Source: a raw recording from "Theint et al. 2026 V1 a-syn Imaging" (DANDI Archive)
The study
Lewy body dementias involve alpha-synuclein aggregates in cortical neurons and impaired visual perception. Thy1-jRGECO1a mice received alpha-synuclein pre-formed fibrils, which seed aggregates, or a control solution in primary visual cortex (V1), and were imaged awake through a cranial window over the following months.

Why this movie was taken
It is one of many sessions collected to compare spontaneous and visually evoked activity. Mouse 324, awake and head-fixed, faces a black screen 1 month after injection (session 1mpi-spont-01); the file does not say which injection it received. Two-photon imaging, upper layers of V1. jRGECO1a brightens in neurons and their processes when they fire; aggregates are not reported. Left: fluorescence. Right: rise above each pixel's 30th percentile in this clip, 0% (black) to +74% (white), smoothed; faint flickering grain is photon noise. Excerpt of 600 of 3000 raw frames (10 Hz), 4 averaged per frame: 150 frames, 0.4 s apart, 0 to 59.6 s. Pixels 1.1 µm. Frames were rigidly aligned, but motion in depth remains and bleaching is uncorrected. Brief events are blurred by averaging. No stimulus is stated; orientation may be rotated or mirrored. The clip was not chosen for its content and may be uneventful.

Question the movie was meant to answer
What spontaneous activity, if any, occurs in this field, where and when?

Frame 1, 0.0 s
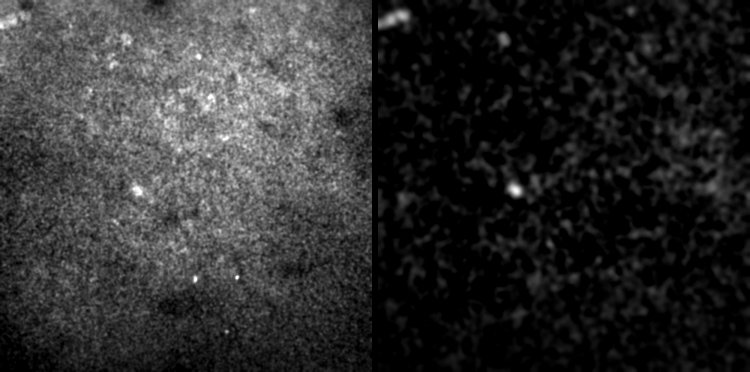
Upper-layer V1 is a dense mesh of pyramidal-cell dendrites, axons and interneurons. In Thy1 lines, the sensor is carried mainly by excitatory pyramidal neurons. When such a neuron spikes, voltage-gated channels admit calcium, which binds jRGECO1a and brightens it within tens of milliseconds; pumps and buffers then clear the calcium. In V1 of anaesthetised Thy1-jRGECO1a mice the signal halves in about 110 to 180 ms (PMC6181368), so a brief burst should be mostly gone one 0.4 s step later, and a longer signal implies continued spiking. With only a black screen, activity here should come mostly from recurrent cortical, thalamic and arousal-related input. Seeded alpha-synuclein could alter that balance, but this mouse's injection is unknown and aggregates are invisible, so one clip cannot test it.

The network is mostly quiet as the clip opens, with a few structures already active. A compact structure left of centre, the size of a small soma or a thick dendrite cut across, stands far above its own baseline, so it has probably just fired. An elongated process at the upper-left edge is also elevated, and a small spot near the top more weakly. Diffuse neuropil on the right is faintly raised, perhaps through weak summed activity. Several tiny bright puncta show no matching rise, so their brightness does not report firing; jRGECO1a is known to accumulate, unresponsive, in lysosomes (PMC4846379). Dark patches are probably vessels or their shadows.

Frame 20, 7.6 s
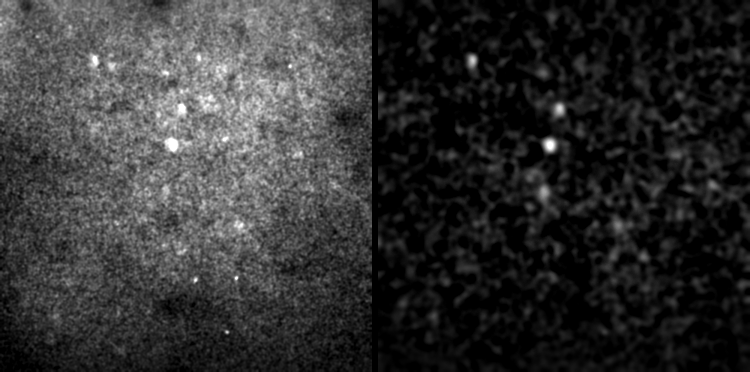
Spontaneous firing in this patch is sparse and brief, passing between small groups of neurons. The structure left of centre that led at the start is near baseline by 0.8 s, and the upper-left process, strong again at 0.4 s, fades by 1.6 s, as expected once firing stops and calcium is cleared. After that lull a soma-sized cell right of and above centre fires strongly and nearly alone, raised from 2.8 to 3.6 s with its peak at 3.2 s. Several separate structures follow at 4.0 to 4.4 s and are down by 5.2 s. Then, at 7.2 s, two neighbours about 40 µm apart, above and left of centre, rise together from near baseline and are still up at 7.6 s, when the lower one is strongest. The upper neighbour had also been active at 4.0 s, so some cells fire repeatedly while others join only once.

Such grouping could reflect shared recurrent or arousal-related input, but two episodes cannot rule out chance overlap. Many active spots are soma-sized, and the strongest one below centre at 4.0 s is ring-like, suggesting calcium in cytoplasm around a dim nucleus. The neuropil rises diffusely by about 6 to 8% from 4.0 to 5.2 s and is back at baseline by 6.0 s, as summed activity in many axons and dendrites would produce.

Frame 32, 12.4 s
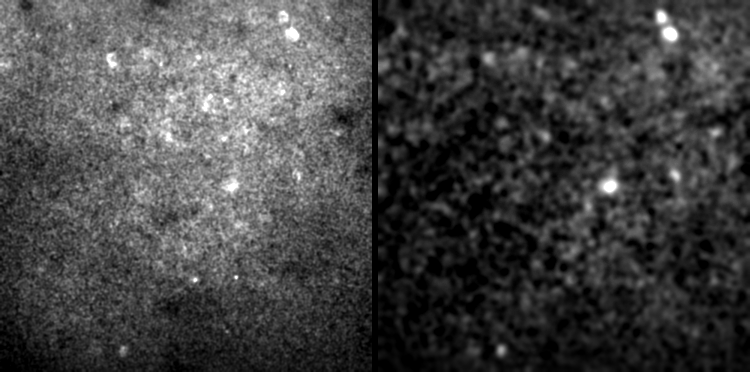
Spontaneous firing returns to a lull, broken by single cells, then recruits another multi-cell group. The 7.6 s group has nearly faded by 8.4 s, consistent with spiking stopping and calcium being cleared. Until 11.6 s the rises are isolated: a left-hand cell fires briefly at 8.8 s, one near the right edge fires more strongly at 11.2 s and is down 0.4 s later, and a structure left of centre stays modestly raised from 9.6 to 11.6 s, probably through repeated spikes.

By 12.4 s, two touching, soma-sized structures near the upper-right edge and another right of centre rise strongly, having been near baseline 0.4 s earlier. Weaker rises occur farther right and near the lower edge. The strongest centre-left cell of 7.6 s does not rejoin, so membership changes between episodes.

The neuropil rises with them, by about 12% over the field and most above and to the right, where it reaches about 16%. Vessel shadows and fixed puncta keep their places and outlines, so this is probably summed activity in axons and dendrites, and it suggests that the firing cells share a broad synaptic drive. A small depth shift cannot be excluded, but would hardly produce the strong, localized rises.

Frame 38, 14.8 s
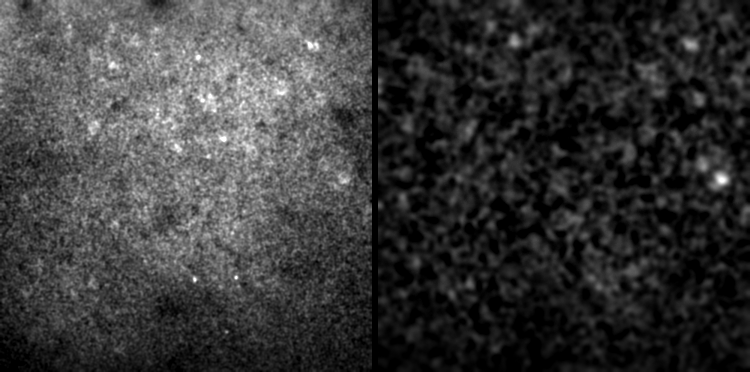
The network stays in a raised, active state for about 2 s as different neurons take turns within it. The strong right-of-centre structure is down to about half at 12.8 s, while the upper-right pair lasts longer, its upper member weakening by 13.2 s and both low by 14.0 s. Two structures in the upper middle rise at 12.8 s. The left one brightens at 13.2 s, when its partner is down, and the partner returns strongly at 13.6 s before fading. At 13.2 s another cell near the upper-right corner, one toward the right and one right of and below centre also rise, most of them for one or two steps. Another neighbour in the upper right stays raised from 13.6 to 14.4 s, probably through repeated spikes. By 14.8 s it has weakened, and a faintly ring-like, soma-sized cell near the right edge leads.

Throughout this handover the neuropil remains about 6 to 13% above baseline, highest at 13.6 s, so individual bursts end while the shared background drive probably persists. Near-complete losses within 0.4 s fit this sensor's fast decay in Thy1 mice (PMC6181368). Staggered recruitment could reflect recurrent excitation, but no consistent path shows.

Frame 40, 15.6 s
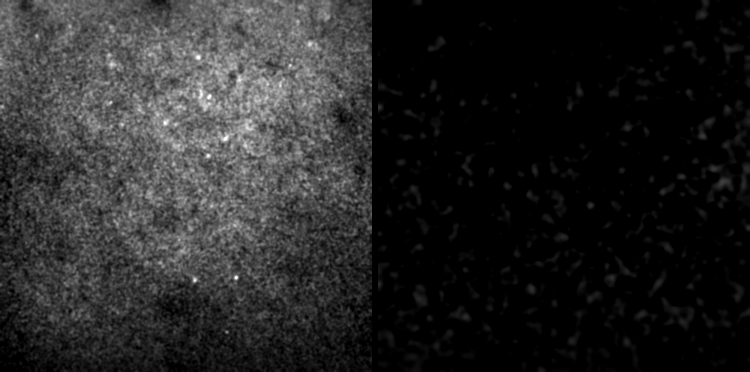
The network drops into a field-wide lull straight after its most sustained active period so far. The ring-like cell near the right edge, which led at 14.8 s, is almost gone by 15.2 s. The neuropil falls from about 6% above baseline at 14.8 s to about 8% below it by 15.6 s, going down first on the upper left and last on the right. Because each point's baseline is an ordinary, moderately active moment, falling below it probably means that the usual background firing of axons and dendrites has paused.

A shift in depth is the main alternative, since awake mice move. But the same vessel shadows, small dark gaps and cell outlines remain as distinct as in ordinary frames, and the fixed puncta only look crisper because the glow around them has dimmed, so defocus explains the drop poorly. A small depth change cannot be excluded. Fewer active inputs, recurrent inhibition after the active period, or a change of arousal could each quiet the cortex this way; behaviour is not shown, so they cannot be separated.

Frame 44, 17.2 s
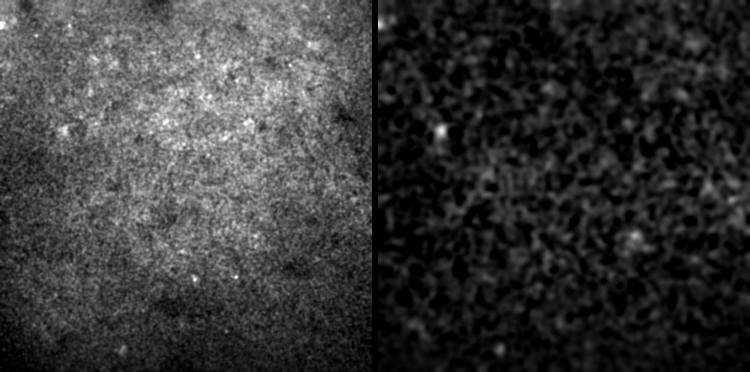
The network comes out of its lull, and background activity and single-cell firing return almost together. The neuropil is lowest at 16.0 s, about 9% below baseline, recovers in part at 16.8 s and is about 5% above baseline by 17.2 s. So a quiet spell of roughly 1.5 s ends with broad re-engagement of axons and dendrites, probably through a returning common input. The few weak compact spots at 16.4 s, including one near the right edge and one below and right of centre, are largely gone 0.4 s later, so they may be brief calcium signals or noise.

Once the background is back, a soma-sized structure at left rises strongly at 17.2 s, as does one in the upper-left corner, so both have probably just fired. A weaker one near the lower edge is already up at 16.8 s and persists, while a diffuse patch right of and below centre strengthens. Strong cells were absent when the neuropil was low and reappear as it rises, which is what shared control of a sparse network predicts, though one cycle cannot establish it.

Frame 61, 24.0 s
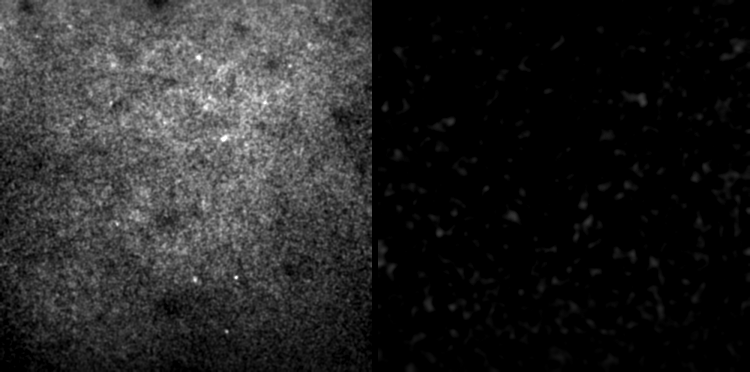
Strong bursts occur in one or two neurons at a time before the network falls quiet again. A cell right of and above centre fires strongly at 17.6 s and fades by 18.4 s. A soma-sized structure right of and below centre is then intensely raised from 18.0 to 18.8 s, with an oblique process beside it at 18.4 s, as if a burst filled a cell body and its attached dendrite with calcium; by 19.2 s it is back near baseline. It lies next to the diffuse 17.2 s patch but not on it, so they may not be the same cell. The left structure of 17.2 s is gone by 18.4 s, while the upper-left corner stays active until then.

At 20.0 s an upper-right cell and one left of and above centre rise as the neuropil climbs about 9%. At 22.0 s two cells, one near the upper-right edge and one above and right of centre, fire very strongly together from near baseline and are weaker at 22.4 s.

The neuropil dips about 5% below baseline at 20.8 s and, at 24.0 s, about 8% below, when no strong cell remains. The anatomy stays sharp and unchanged, so these probably are repeated short lulls in network activity rather than losses of focus.

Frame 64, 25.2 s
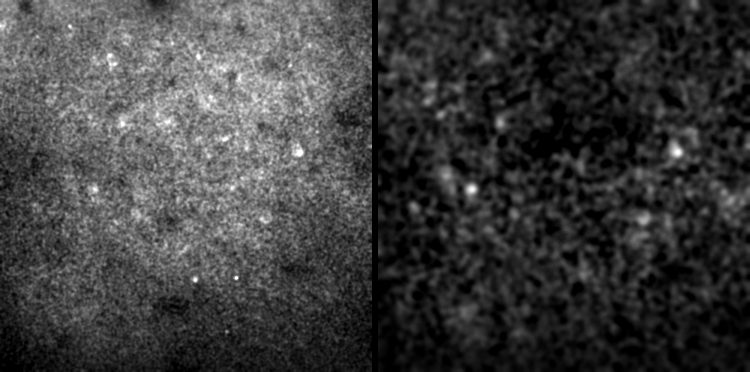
The network leaves another short lull, and a few neurons fire as its background activity returns. The neuropil is still about 6% below baseline at 24.4 s, rises to about 5% above it by 24.8 s and to about 9% by 25.2 s. With vessel shadows and fixed puncta unchanged, so broad a rise probably reflects many axons and dendrites becoming active together. A paired, soma-sized structure at upper left shows little lasting rise above its own baseline, so not every visible cell takes part.

A soma-sized cell right of and above centre, faintly ring-like, is already raised at 24.8 s and climbs further by 25.2 s. It lies where the solitary cell of 3.2 s did, so the same neuron has probably fired again. A compact structure at left rises clearly only at 25.2 s, one step after the background began to recover. Weaker rises appear below the right-hand cell and near the right edge. These separate sites could share arousal-related or recurrent input; strong cells have now followed more than one lull, which favours a common influence without identifying it.

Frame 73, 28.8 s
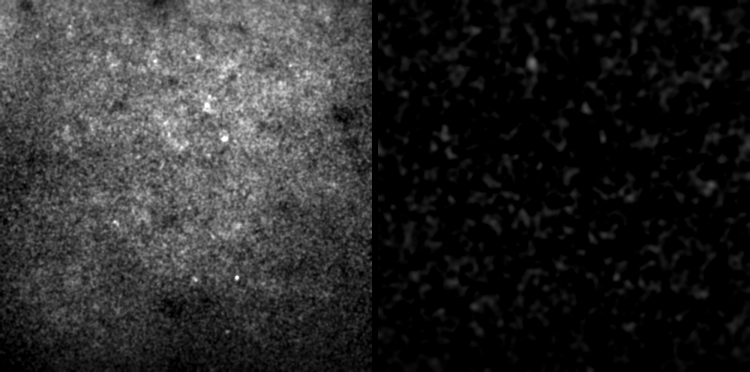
The network recruits another short-lived, scattered group of neurons before its activity ebbs again. The two cells leading at 25.2 s have largely dropped back by 25.6 s, as this fast sensor would show when a burst ends, and the neuropil settles toward baseline by 26.4 s.

As the neuropil climbs again, a soma-sized cell near the lower edge, left of centre, is weakly raised at 27.2 s, peaks at 27.6 s and is weaker by 28.0 s. That course fits a brief spike burst followed by clearance. At 27.6 s, with the neuropil about 10% above baseline, structures in both upper corners and the upper middle are also raised. By 28.0 s the upper-left one has faded, while a neighbour of the upper-middle structure and another to its right become stronger, and a ring-like cell below centre rises modestly. The upper-middle neighbour is still up at 28.4 s. Staggered firing on top of a shared drive would explain this.

By 28.8 s no strong cell remains and the neuropil is about 4% below baseline, a milder lull than at 15.6 or 24.0 s. Again the anatomy is unchanged, so fewer active axons and dendrites explain it better than a loss of focus.

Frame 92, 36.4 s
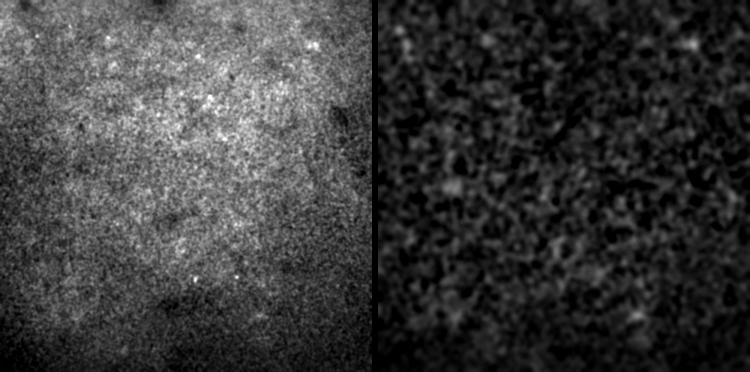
The network resumes sparse firing after its lull, and activity passes between small sets of neurons, one of which recurs. A structure near the top is up first, at 29.6 s. A soma-sized one left of and above centre is strongly raised from 30.0 to 30.4 s but near baseline by 31.2 s, by when different sites at left and right are up. The right-hand one lies along a thin oblique process and is raised again at 32.8 s, which needs fresh spikes because residual calcium would have cleared. The cell right of and below centre that burst at 18.4 s rises briefly at 31.6 s.

At 33.2 s the two upper-middle neighbours that fired together at 7.2 s do so again, with a cell in the upper-left corner, and all are weaker at 33.6 s. This repetition suggests that they share input or connections; other work finds recurring spontaneous ensembles in V1 layer 2/3 (PMC8376248).

By 34.0 s the field is nearly quiet although the neuropil stays around baseline, so cells can fall silent without a network-wide lull. At 34.8 to 35.6 s the cell right of and below centre fires strongly, almost alone, while the top structure rises weakly again at 35.2 s. By 36.4 s it is down, and the neuropil is about 7% raised, probably through summed activity.

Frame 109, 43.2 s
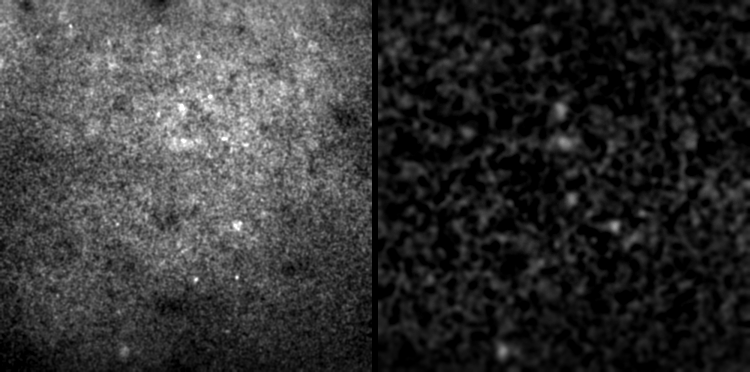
The network moves from a mild lull into a strong multi-cell episode, followed by prolonged activity in one neuron. At 38.4 to 38.8 s the neuropil is about 3% below baseline and few cells are up. By 39.6 s the upper of the two upper-middle neighbours is rising, and at 40.0 s both stand far above baseline, with two structures near the upper-left corner, including the corner cell that joined them at 33.2 s. The neuropil climbs about 8%. At 40.4 s the lower neighbour and one corner cell persist while new cells rise strongly at left, lower left and right of and below centre, so the episode widens across the field over about 0.8 s.

By 40.8 s most have dropped back, as a brief burst would. The cell right of and below centre that burst at 18.4 and 35.2 s now becomes intensely raised, stays strong to 42.0 s and weakens from 42.4 s. Repeated spikes probably keep its calcium up, since clearance should take a fraction of a second. Cells at upper left and right join briefly at 42.4 s, and one near the lower edge peaks at 42.8 s.

At 43.2 s the upper of the two neighbours rises modestly beside a different site, already faintly raised at 42.0 s, so membership changes around a partly recurring core.

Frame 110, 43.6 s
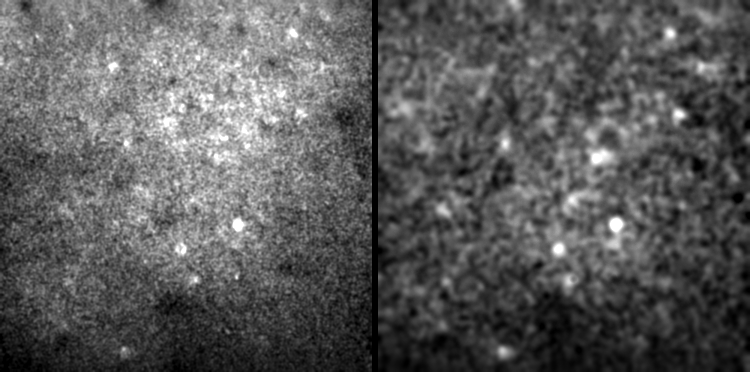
The whole network is driven at once, in the largest and most synchronous event so far. Within 0.4 s the neuropil jumps from about 3% to about 25% above baseline, by nearly the same amount in every quarter of a field some 400 µm across, as expected if axons and dendrites everywhere receive a common volley. Several cells fire on top of it. The soma-sized cell right of and below centre, weakened at 43.2 s, is intensely raised again. A ring-like one below centre, which was active at 4.0 s, goes from baseline to strongly raised, and so does one right of and above centre. Smaller rises appear at upper right, near the centre and left of centre, while the lower-edge cell stays up.

Vessel shadows and puncta keep their places and shapes, so a shift in depth is an unlikely cause; a punctum looks dimmer only against its brightened surroundings. In other mouse V1 recordings, neuropil fluctuations are likewise coherent over at least 200 µm (PMC5519560). The source could be thalamic input, a burst of arousal or movement, or recurrent excitation spreading too fast to resolve here, and nothing in the clip separates these.

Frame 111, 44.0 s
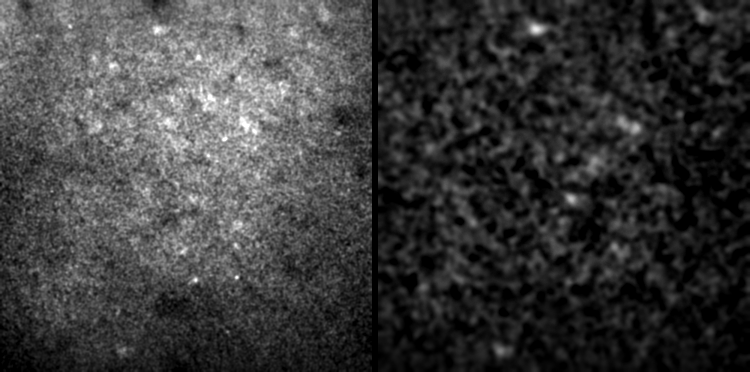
The network-wide volley is already ending, and most neurons stop firing almost as abruptly as they began. The neuropil falls from about 25% to about 8% above baseline within 0.4 s. The two intensely raised cells below centre drop to near baseline in the same step. That suits a short burst: in Thy1 mice this sensor halves in 110 to 180 ms (PMC6181368), so roughly a tenth to a quarter should be left one step later. The anatomy is unchanged, so no loss of focus is needed, and the ring-like cell's single-step rise and fall is probably a real, brief response.

The remaining activity is not uniform. A compact structure near the top rises from low to strong, and a touching pair right of and above centre is also raised, so some neurons fire as the volley fades. A small site below and right of centre, up since 42.8 s, stays raised, and the lower-edge cell is weaker, consistent with continued or waning spikes. So sharp a stop could reflect feedback inhibition after synchronous excitation or simply the end of a brief input; inhibition is not measured here.

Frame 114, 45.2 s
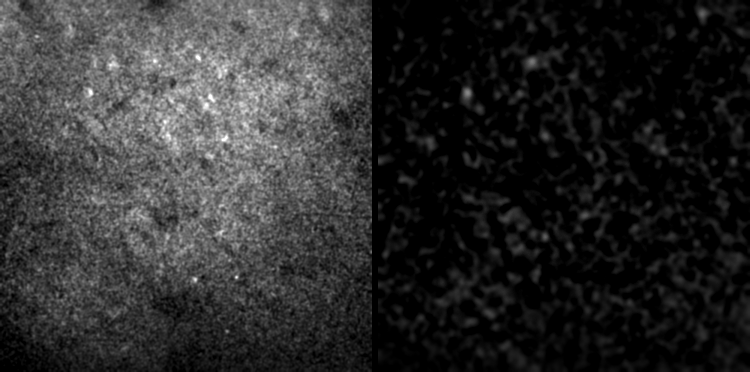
The network settles to its resting level after the volley, leaving almost only one neuron active. The neuropil is about 1% below baseline from 44.4 to 45.2 s, an ordinary quiet level rather than a deep lull. Several cells active at 44.0 s, near the centre and the lower edge and in the pair right of and above centre, are no longer clearly raised, while the top structure lingers weakly at 44.4 s. Their firing has probably ended, because the same vessel shadows, dark gaps and puncta remain in view.

One compact upper-left structure, below the familiar pair, fires against this quiet: it is raised at 44.4 s, peaks at 44.8 s and weakens by 45.2 s. It was also active at 42.4 s and earlier, at 4.8 and 38.0 s, so it is probably a neuron that bursts repeatedly and here outlasts the volley. A left-edge spot is weakly up only at 44.8 s and could be a brief response or noise.

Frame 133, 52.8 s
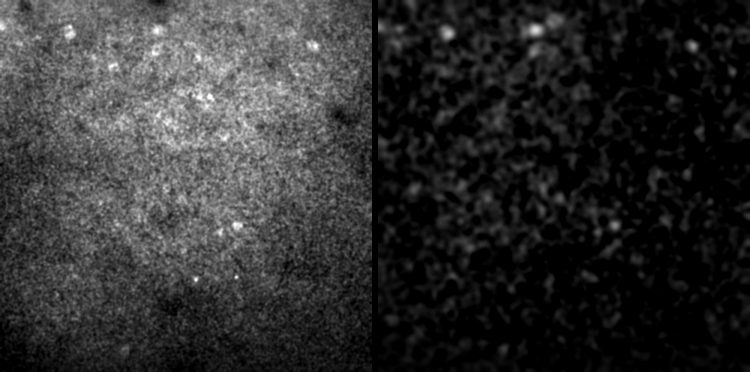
The network dips once more, then resumes firing that passes quickly between single cells and pairs. The neuropil is about 6% below baseline at 45.6 s and still low at 47.2 s, with a structure near the top up between them, and it recovers by 48.0 s. One member of the upper-left pair is raised at 47.6 s and more strongly at 48.8 s while its partner barely rises, so one cell of the pair is firing alone. It is back near baseline at 50.4 s.

Below and right of centre, a neighbour on the left leads at 48.8 s. Then, at 49.2 s, the cell that dominated 40.8 to 43.6 s fires very strongly together with one above centre, and both are still up at 49.6 s. A left-hand cell takes over at 50.0 s. At 51.6 to 52.0 s a different left-hand cell, a central structure and one in the upper-left corner rise in turn. The lower-right cell is up again at 51.6 s and weakly at 52.4 to 52.8 s, probably through scattered spikes.

By 52.8 s the strongest activity is near the top and upper-left corner, with a smaller rise at upper right. The neuropil is raised only on the upper left, so background drive can also be local. No consistent path of spread is evident.

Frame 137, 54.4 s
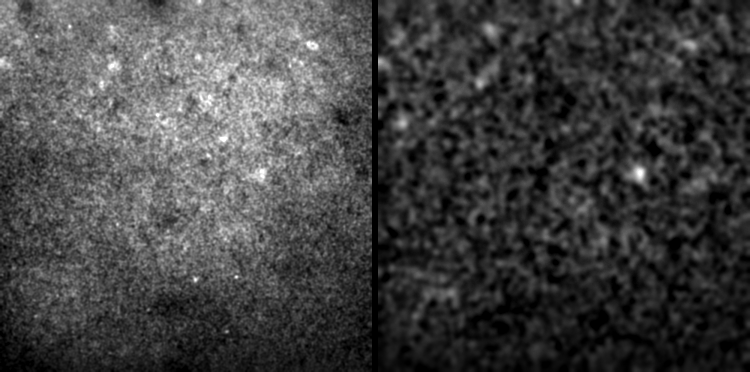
Background activity ebbs and then surges across the network, and one neuron right of centre fires with the surge. The cells leading at 52.8 s, near the top, at upper left and upper right, and the one below and right of centre, have nearly all dropped to baseline by 53.2 s. The neuropil sinks about 4% below baseline by 53.6 s. It is back to about 4% above at 54.0 s with no strong cell standing out, and about 12% above by 54.4 s, almost evenly over the field.

So the broad input to axons and dendrites begins to rise one step before the strongest cell does. The soma-sized structure right of centre rises strongly only in that last step, well beyond its surroundings, so it has probably just spiked. It lies on the site of the weaker rises at 31.2 and 32.8 s, probably the same neuron. Weaker rises at the left, upper left and upper right may be further recruits. Vessel shadows and puncta hold their form, so summed neural activity explains the diffuse lift better than a shift in depth.

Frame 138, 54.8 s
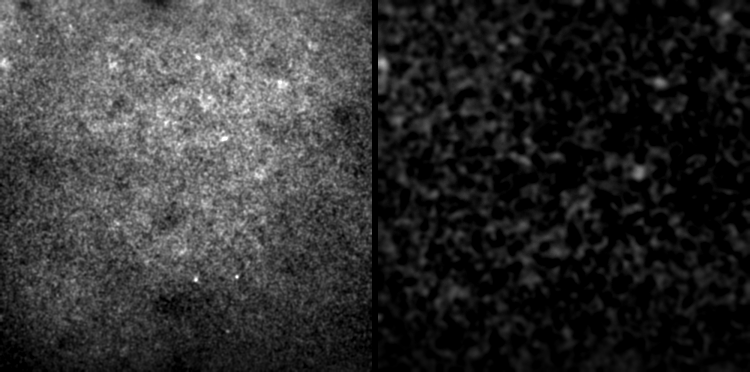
The surge is brief: the network returns to its resting level within 0.4 s while the neuron right of centre probably fires a little more or is still clearing its calcium. Its signal drops by about half but stays in place above its surroundings, whereas the neuropil falls from about 12% to about 1% above baseline. The drop leaves the left side slightly raised and the right at or just below baseline, and the compact upper-right structure of 54.4 s disappears. These losses match the sensor's fast decay once firing stops, and the anatomy has not changed, so loss of focus is not needed to explain them.

As the others stop, a different compact structure farther up, right of and above centre, rises modestly from near baseline and is distinct in the fluorescence, so it has probably fired a brief burst. A left-edge structure also stays raised, and a weak spot appears in the upper-right corner. As after the volley at 43.6 s, the shared activity ends together while single cells briefly outlast it.

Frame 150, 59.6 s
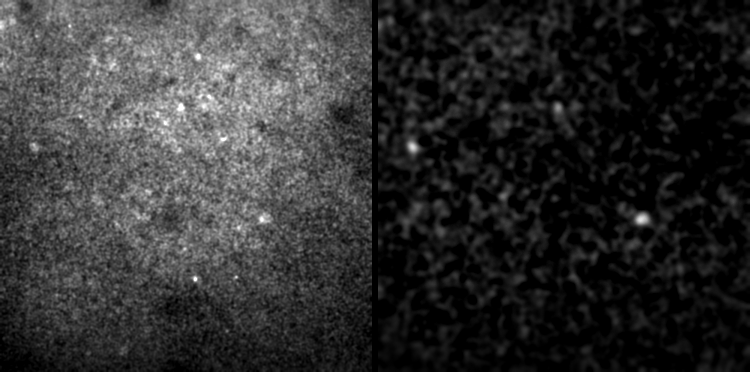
The network falls into a last deep lull, gives a brief multi-cell episode, then returns to sparse firing in changing neurons. The neuropil is about 8% below baseline at 55.2 and 55.6 s, right after the surge, and recovers partly by 56.4 s, with its lower half leading. The vessel shadows and lower puncta are unchanged, so this is most likely reduced background activity, although a small depth change cannot be excluded here. At 57.2 s the often-active cell right of and below centre rises strongly, with the upper-left corner cell, and weaker rises occur at upper left and upper middle.

Most are down by 57.6 s, when the neuropil dips again by about 5%. At 58.0 s one site above centre leads, but it coincides with a fixed punctum and is not clear evidence of firing. Another site in the upper-left corner is raised at 58.8 s.

A left-hand cell rises at 59.2 s and persists to 59.6 s, when a right-hand neighbour of the 57.2 s leader, but not that leader, fires strongly. A weak upper-middle rise also returns. Neither comes with a general lift, so single cells can fire without network-wide drive. Across the clip, then, sparse firing rides on a background that swings between lulls and brief surges.

